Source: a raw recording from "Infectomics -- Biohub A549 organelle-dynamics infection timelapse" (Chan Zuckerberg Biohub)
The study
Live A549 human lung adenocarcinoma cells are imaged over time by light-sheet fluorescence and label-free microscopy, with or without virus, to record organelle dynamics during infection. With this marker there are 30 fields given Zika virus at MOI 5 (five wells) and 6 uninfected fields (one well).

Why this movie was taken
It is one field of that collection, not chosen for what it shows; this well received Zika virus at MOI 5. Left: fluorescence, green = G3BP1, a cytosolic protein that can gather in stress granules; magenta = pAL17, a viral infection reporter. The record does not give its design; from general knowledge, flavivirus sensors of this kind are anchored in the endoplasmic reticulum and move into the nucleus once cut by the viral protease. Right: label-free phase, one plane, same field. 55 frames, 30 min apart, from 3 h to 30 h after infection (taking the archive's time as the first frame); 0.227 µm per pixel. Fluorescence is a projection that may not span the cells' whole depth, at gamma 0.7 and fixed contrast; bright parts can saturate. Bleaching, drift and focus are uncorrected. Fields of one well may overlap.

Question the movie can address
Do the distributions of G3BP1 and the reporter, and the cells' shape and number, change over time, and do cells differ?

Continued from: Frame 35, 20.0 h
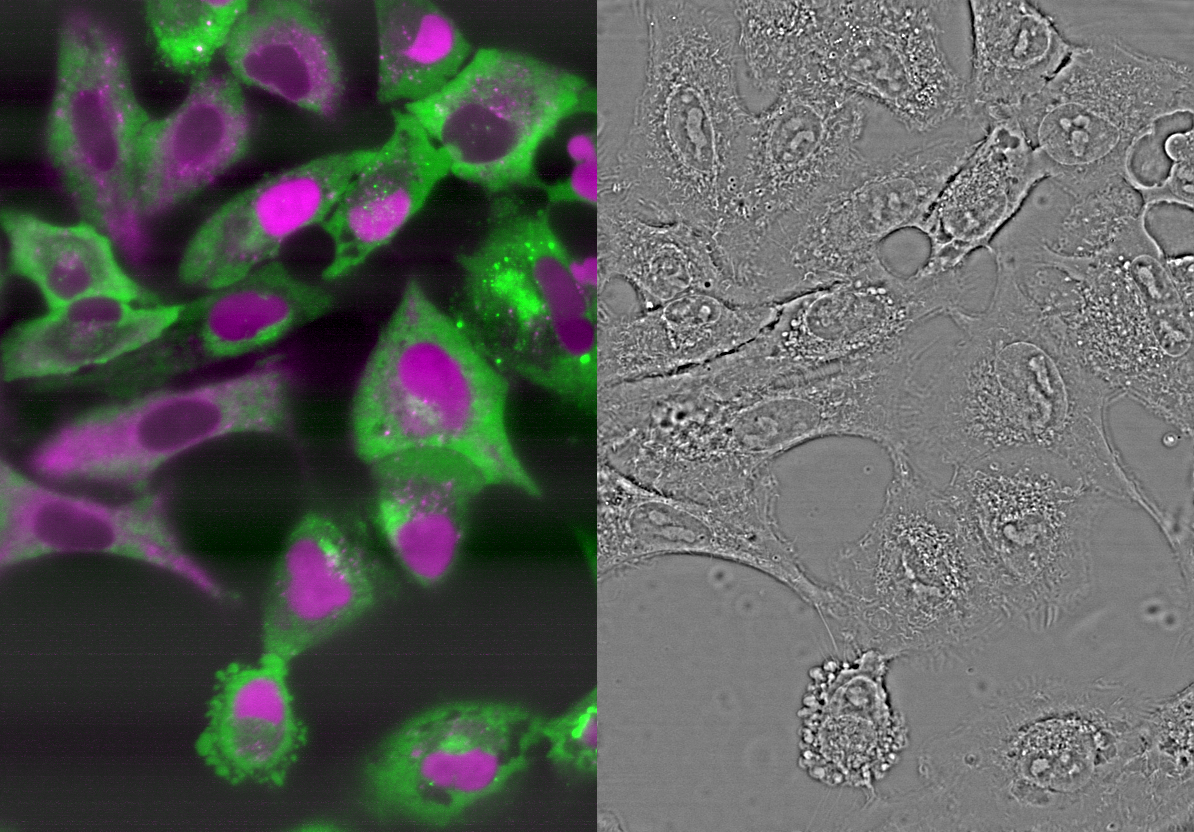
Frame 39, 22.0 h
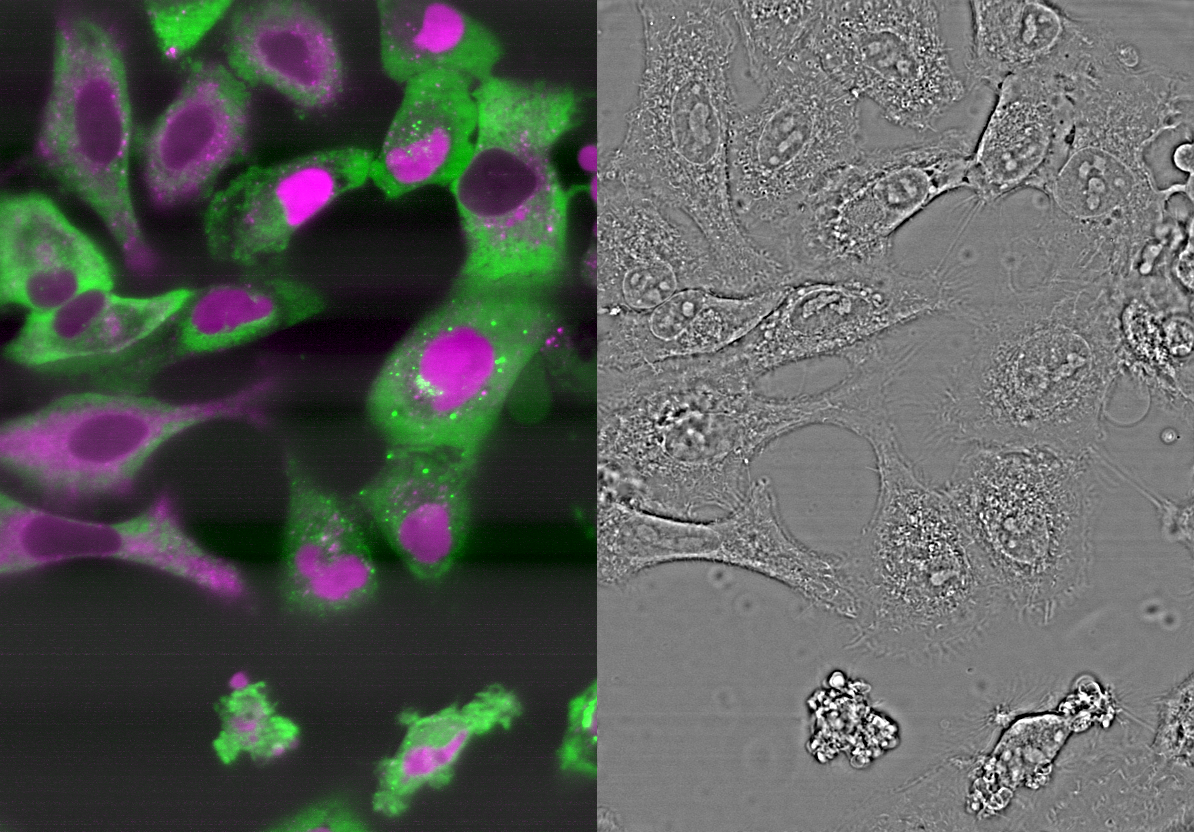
Cell loss is accelerating, with failures taking about 30 to 60 min after long periods of attachment. The right-edge cell, flat and granule-bearing at 20 h, contracted and blebbed by 20.5 h. By 21 h it was a ragged remnant with a weakly G3BP1-containing blister, and its granules were gone. The bright lower cell lost its blebs and re-extended by 20.5 h, then shrivelled by 21 h and is now a fragmented body, so that recovery was brief. It still holds bright G3BP1, so its fragments are probably largely sealed. The cell to its right collapsed by 21 h. It has partly re-elongated around a discernible nucleus, so its death is unconfirmed.

The large cell, already reporter-rich in its nucleus, condensed G3BP1 into peripheral dots from 20.5 h. They persist, while G3BP1 also concentrates beside the nucleus, which again fits condensation after probable cleavage. Its lower neighbour is the second granule-bearing cell, whose dots had dispersed by 20 h and re-formed by 21.5 h. The first granule-bearing cell had also cleared and regains dots by 22 h. Granules therefore come and go in both, as in the right-edge cell.

The once-riddled upper-pair cell is continuous again and now carries small G3BP1 dots by its nucleus. The upper-right cell, with a dim nucleus, extended toward the large cell after the right-edge cell collapsed. It and the left-hand dim-nucleus cells remain intact.

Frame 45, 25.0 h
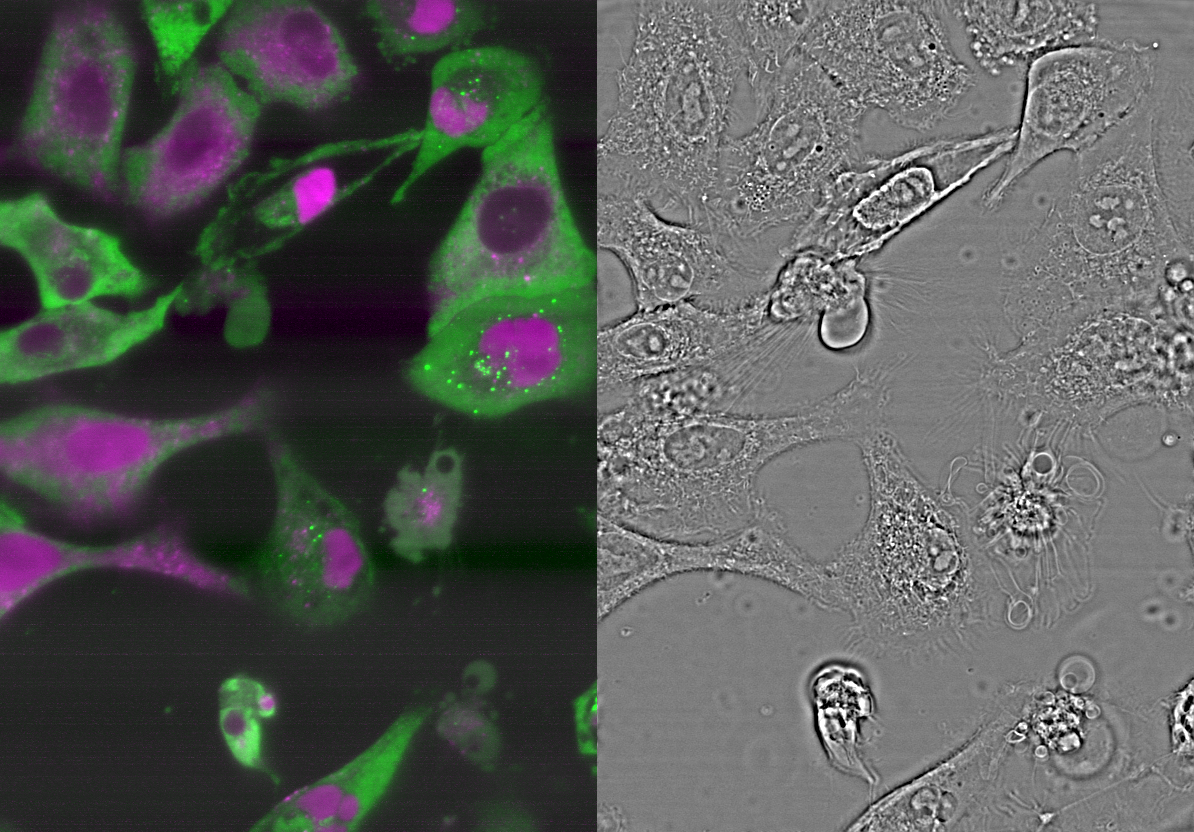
Cytopathic damage is advancing while viral cleavage probably reaches late-responding cells. The second granule-bearing cell still had re-formed G3BP1 dots at 24 h, 11 h after its first ones, but by 24.5 h it had collapsed to a spiky remnant and is now blistered and dim. The central cell with the indented nucleus lost most of its perinuclear G3BP1 crescent from 24 h, before collapsing between 24.5 and 25 h into granular debris with a smooth, weakly G3BP1-containing bleb. Dispersal before failure resembles neither lasting recovery nor simple granule build-up. The lowest cell that had re-elongated shrank again and faded, so its death is now likely.

The two elongated left-hand cells, daughters of the division seen at 8 to 8.5 h, had dim nuclei at 22 h. Both gained nuclear reporter from about 23.5 h without clear granules or division, which fits delayed cleavage. The upper-right nucleus stays dim.

In the large cell, the G3BP1 patch beside the nucleus has given way to scattered dots, so condensates remain dynamic. The left partner of the upper pair, smooth and spread until about 21 h, is reduced to thin strands around a compact, very reporter-rich nucleus; retraction and vacuolation both remain possible. The once-riddled partner beside it stays continuous, with G3BP1 dots by its nucleus.

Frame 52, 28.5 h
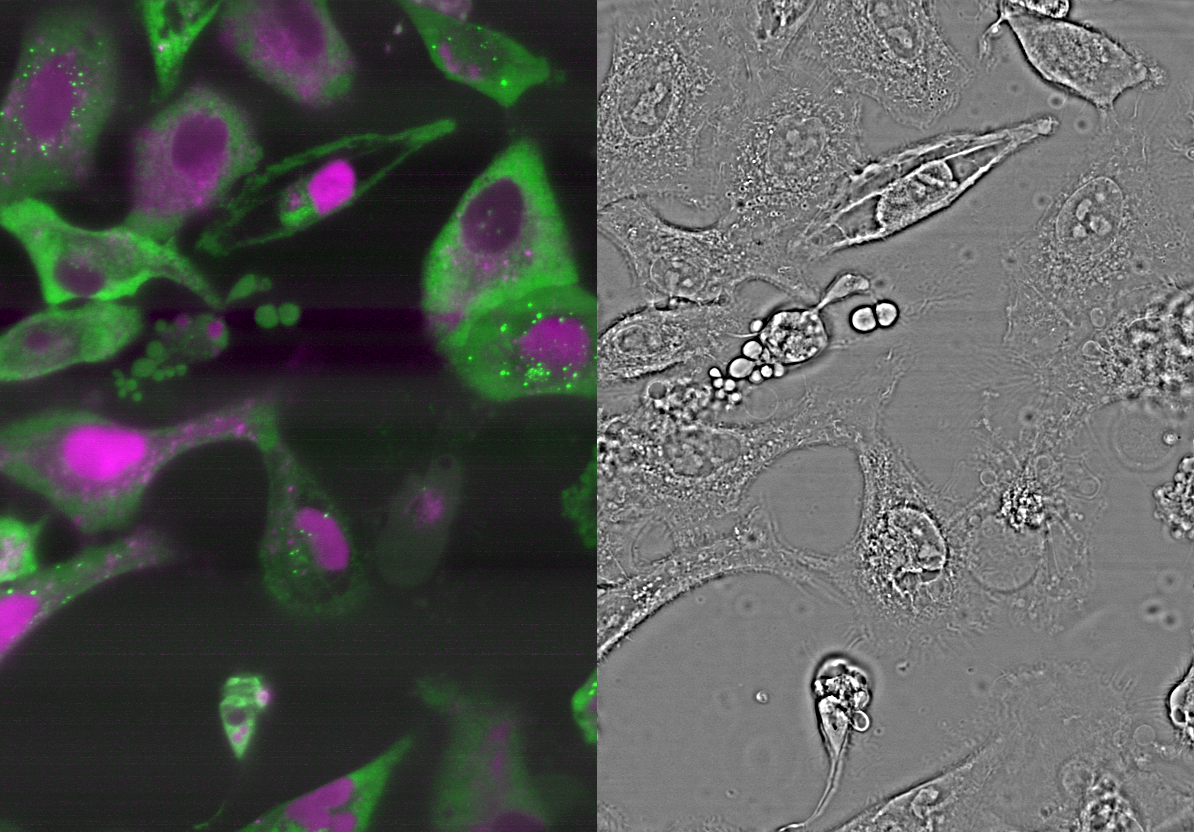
Infected cells are still failing, but not all in the same way. The central cell that collapsed by 25 h broke into a cluster of rounded bodies by 25.5 h, which later scattered. They retain G3BP1, so at least some are probably sealed, as in apoptotic fragmentation. The dead cell to its lower right instead formed one large, fading blister, more suggestive of membrane leakage. The top-edge cell with a reporter-rich nucleus was intact at 26 h and ragged by 27 h. Beside it, the once-riddled cell contracted to a spindle by 27 h but keeps its G3BP1 dots and smooth outline, so it is not clearly dead.

Late responses continue. The upper of the two elongated left-hand cells gained strong nuclear reporter by 26.5 h, supporting delayed cleavage; the lower one has carried small G3BP1 dots since about 26.5 h, after its own nuclear gain. The far upper-left cell condensed G3BP1 from 28 h without a strongly reporter-rich nucleus, so obvious prior cleavage is not required. The upper-right nucleus remains dim.

The thin-stranded cell has kept a thin outline since 25.5 h enclosing label-free spaces on both sides of its nucleus, which favours vacuolation over retraction.

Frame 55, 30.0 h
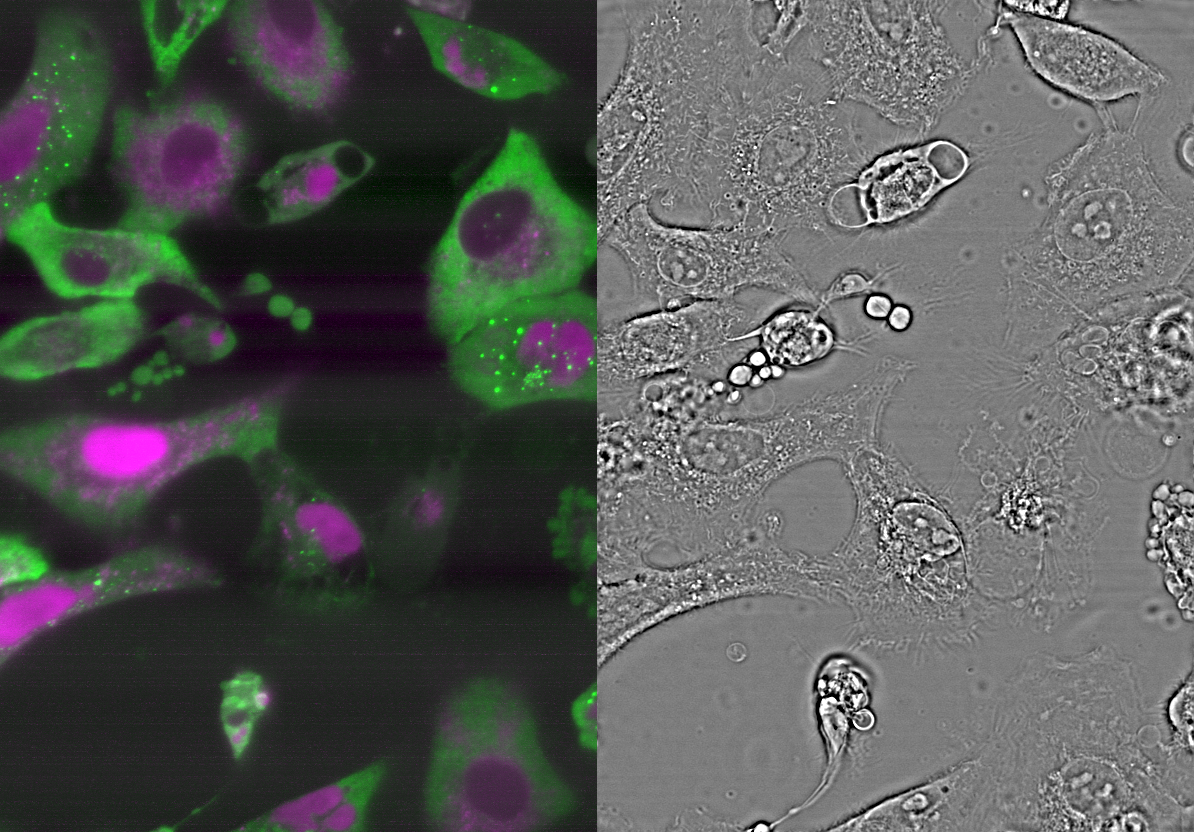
The thin-stranded upper cell failed abruptly between 29.5 and 30 h, after keeping its elongated form. It has shortened around two smooth, round, label-free compartments, one at each end, while its nuclear reporter and G3BP1 have dimmed. The spaces probably rounded up as tension was lost, which further favours membrane-bound vacuoles, though newly swollen blisters would look similar; the dimming suggests leakage.

The far upper-left cell has kept its granules since 28 h, and its nucleus has become more reporter-rich. Detectable cleavage may therefore follow G3BP1 condensation there, the reverse of the earlier order, though a change in cell shape could contribute.

In the lower central cell, granules persist while the diffuse G3BP1 pool thins and dark spaces open at its margin, perhaps early vacuolation. Granules also persist in the broad right-hand cell, whose upper neighbour still has a dim nucleus. So at 30 h neighbours still range from little evident cleavage to death, probably reflecting unequal infection timing or antiviral responses.

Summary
At 3 h these A549 cells formed a motile, attached sheet with diffuse G3BP1 and mainly perinuclear pAL17 reporter. They crawled, blebbed reversibly and divided despite virus exposure. From about 7 to 8.5 h some interphase nuclei gained reporter, clearly by 12 h, probably as viral protease accumulated and cut the ER-anchored sensor. Several affected nuclei also curved around perinuclear material, where ER may have been remodelled.

G3BP1 condensed in the first cell by 9.5 h, in a second by 13 h and in others later. This fits stress granules formed when translation stalls, perhaps through PKR; Zika usually limits them, so few cells carry them in other work (PMC6613768). Some condensates merged, dispersed or reappeared. Collapse began at 15 h and spread, often within 30–60 min after hours of attachment. Meanwhile cells with dim nuclei still divided at 16 and 18 h, and two gained nuclear reporter only after about 23 h. By 30 h, cells with little evident cleavage sat near granule-bearing and dead neighbours.

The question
The movie answers largely yes. It clearly shows changing distributions and strong differences between cells: compare 3 h (diffuse G3BP1, dim nuclei) with 12 h (uneven nuclear reporter), 9.5 and 13 h (granules), and 30 h (mixed fates). Shape changes are clear in the nuclei curved at 12 h and the collapses at 15, 21, 25 and 30 h. Division added cells early and intact cells were later lost, but migration across the field edge prevents a reliable count. Two uninfected fields of one well support attribution to Zika: through 30 h they stayed crowded, with dim nuclei and no clear granules, while a second infected well repeated bright nuclei, granules and deaths. Lobed nuclei occur without virus too, so curvature alone is weak evidence. There is no direct viral stain, and reporter brightness steps across all wells examined near 8.5 and 17.5 h, so small changes there need comparison with neighbours. Nuclear reporter supports cleavage without proving it.

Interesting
1. Sister cells seem to share response timing. The pair born by 4.5 h were the first two to die, at 15 and 16 h; the pair born by 5 h became the first two with clear granules; the pair born by 8.5 h became the two late reporter-gaining cells. Sisters may inherit similar viral loads or antiviral states. Confidence is moderate: identities could be followed, but there are only three pairs and sisters stay close together. Test by lineage tracking against unrelated neighbours, with viral RNA staining.

2. G3BP1 condensates come and go: the right-edge cell largely cleared its dots by 18 h and re-formed them by 19.5 h, and both early granule-bearing sisters cleared by about 20.5 h and re-formed dots by 21.5–22 h. This could be cycles of translational arrest, as in interferon-treated hepatitis C-infected cells (PMC4996823), or viral antagonism. Confidence is high for the change, low for the mechanism. Test with faster imaging, a translation reporter and PKR knockout.

3. G3BP1 concentrates in nuclear hollows, and this patch vanished or dispersed around collapse at 15 and 25 h. It may gather near replication membranes, since G3BP1 is found in Zika replication complexes (PMC6613768), or merely fill thick cytoplasm. Confidence is low to moderate. Test by co-imaging double-stranded RNA, NS3 and an ER marker with a volume control, followed by correlative electron microscopy.

